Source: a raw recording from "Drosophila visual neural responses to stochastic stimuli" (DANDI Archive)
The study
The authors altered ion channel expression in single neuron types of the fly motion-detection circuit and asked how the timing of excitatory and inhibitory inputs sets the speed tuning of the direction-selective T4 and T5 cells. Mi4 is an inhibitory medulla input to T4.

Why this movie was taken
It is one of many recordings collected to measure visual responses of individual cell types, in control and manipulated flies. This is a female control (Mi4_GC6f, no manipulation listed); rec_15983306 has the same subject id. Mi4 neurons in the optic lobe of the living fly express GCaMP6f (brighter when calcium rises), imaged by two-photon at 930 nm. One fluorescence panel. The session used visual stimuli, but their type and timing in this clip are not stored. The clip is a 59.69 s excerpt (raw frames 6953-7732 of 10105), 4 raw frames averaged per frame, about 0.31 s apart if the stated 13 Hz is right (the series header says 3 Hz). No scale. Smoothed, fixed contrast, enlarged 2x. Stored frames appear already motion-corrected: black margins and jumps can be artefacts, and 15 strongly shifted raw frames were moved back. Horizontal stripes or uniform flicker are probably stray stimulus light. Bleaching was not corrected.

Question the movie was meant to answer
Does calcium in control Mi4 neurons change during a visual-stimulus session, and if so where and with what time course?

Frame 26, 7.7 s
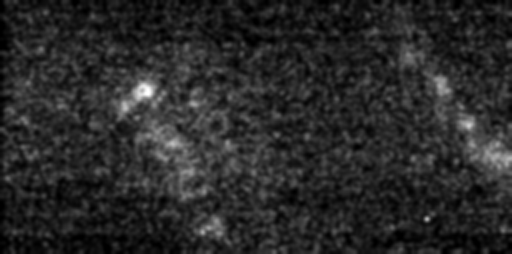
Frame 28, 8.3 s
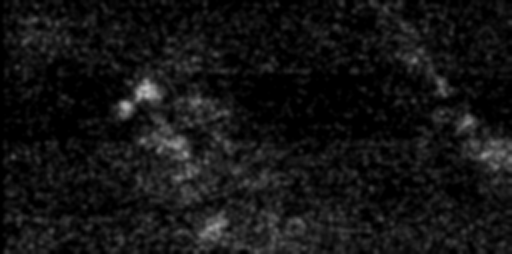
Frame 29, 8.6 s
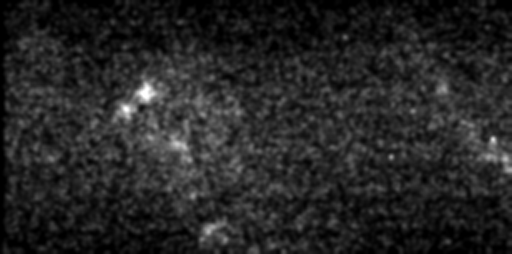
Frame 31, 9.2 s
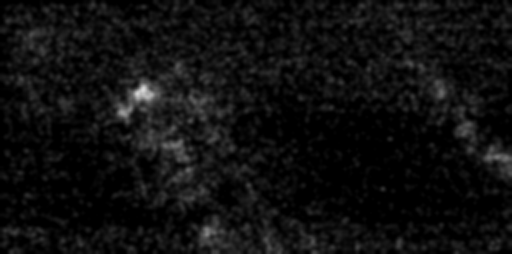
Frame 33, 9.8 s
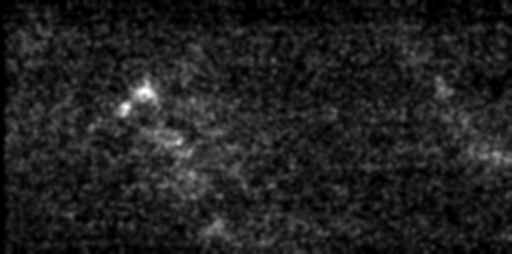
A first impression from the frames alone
Mi4 fluorescence cycles with about a 10 s period, locked to fine stray-light stripes. Frames: six striped intervals (near 3, 13, 23, 33, 43 and 53 s) match brighter arbors, with fading over about a second after the stripes stop. The notes put the average gain at 35-45% over the first four cycles, measured against neighbouring tissue. Known: Mi4 has slow, sustained ON-pathway responses. Inference: this is a maintained visual response shared by several columns. Its sign is open, because excitation in the striped condition and suppression in the gaps would look alike.

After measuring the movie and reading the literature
Fly motion-circuit cells dim during flickering light
In one living fly, 10 of 25 Mi4 cell branches dimmed by about a quarter each time the light seemed to flicker and brightened again when it was steady, although stray light was equally bright on average; other flies were mixed, and the cause is untested.

The tests this claim most needs could not be run: the stimulus log is not stored, depth movement was not recorded, there is no unstimulated baseline, and only 780 of 10105 raw frames are here. Cause and mechanism are therefore untested.

What is seen is a slow, repeating change in Mi4, a cell type that inhibits the fly's T4 motion detectors. Unlabelled tissue alone gives a 10.04 s alternation of striped and unstriped stray light. Ten of 25 arbors are locked to it, all brighter in striped intervals, by a pooled 32%, in five of five cycles; no held-out background tile of 68 is. No arbor passes at six other periods. Because arbors were chosen by locking, 32% is an upper estimate; averaged over all labelled tissue the change is 16%, with the last cycles only 6% and 4%. Fifteen arbors, including the brightest structure, fail.

Averaging four frames, smoothing, clipping and excerpting are unlikely to have made it. Clipping could move the background by 0.6 raw units at most, and unsubtracted signals change by 22-39% in responsive regions. Excerpting does limit it to six cycles, and motion correction leaves depth unchecked.

The stray light has the same mean in both states but far larger variation in the unstriped one (SD 15.3 against 4.2). So the stripes probably mark a steady screen and the gaps random flicker. The arbors are then dimmer in flicker at equal mean stray light, and regressing out recent stray light leaves the difference unchanged (0.299 to 0.308). Stray light need not equal luminance where each cell looks. The fall takes about 3 s, not the 1 s first noted.

It does not hold in every fly. Another fly repeats it (7 of 23 arbors, with one reversed). The same fly's other recording is weak (4 of 34), a third fly is mostly reversed (3 of 4 locked arbors), and a fourth shows none of 40. I first thought the affected arbors are those that follow light: true in two movies (Spearman 0.71 and 0.54), untrue in three, and in the main movie two locked arbors ran against the light.

The source paper could not be opened. The nearest paper opened, a review (PMC7069908), describes Mi4 as a low-pass cell; a lower level in flicker than in steady light is what remains, and my search was thin. A linear slow ON cell would not show it, so a compressive step or contrast-driven inhibition is a reasonable inference only. The signal is probably stimulus-locked and neural (85%); suppression by contrast at truly matched luminance is less certain than not (45%).

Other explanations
1. Stray light, line subtraction or clipping: under 5%. Unsubtracted change +22 to +39%; 0/68 tiles; background median equal, 56.5 vs 56.5; largest clipping bias 0.59 raw units. 2. Depth movement locked to the stimulus: about 10%. Lateral mean shift is about 0.2 half-size px and the bright spot is flat, but depth is unmeasured; arbors of opposite sign and the 0.851 vs 0.813 pattern match fit it, though no such drop occurs in rec_15983306 or rec_15983406. 3. Spontaneous rhythm of similar period: about 5%; the locking recurs in a second fly and wrong periods pass almost nothing. 4. Luminance in the receptive fields not matched although stray light is: about 20%; cannot be tested. Stray light dips by about 2 units mid-flicker in the main movie. 5. Excitation by steady light rather than suppression by flicker: cannot be separated without a baseline. 6. Labelled processes other than Mi4 or different layers: could explain mixed signs; untested.

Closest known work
Nearest opened: PMC7069908 (review): Mi4 is a low-pass T4 input measured with white-noise calcium imaging. Same: cell, slow dynamics, noise stimulus. Left as new: a lower mean level in flicker than in steady light in some arbors. Others opened, passages only: PMC8371135, uses 3 s grey before noise and cites a linear Mi4 model; T5 inputs. PMC11450186, luminance gain control in medulla Tm cells, no Mi4 match. PMC13211874, C2/C3 feedback, C2 acts on L5, the main input to Mi4; Mi4 not recorded in passages read. PMC13643278, no Mi4 match. Papers on contrast adaptation in fly motion circuits and signal compression in fly medulla are recalled only; title searches did not return them.

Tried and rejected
Line subtraction, clipping, lateral motion and global gain as causes. Linear luminance as the cause: offset survives regression, for stray-light luminance only. Strictly repeated flicker: epoch correlations median 0.28-0.39, maximum 0.66, so exact repeats unsupported but not excluded. Claim that responsive arbors generally follow luminance: rejected as general, holds in 2 of 5 movies. First control-tile run failed with a code error, redone. Two last searches refused for quota. The wording 'repeats in two of four' in the first draft was narrowed to one clear and one weak.

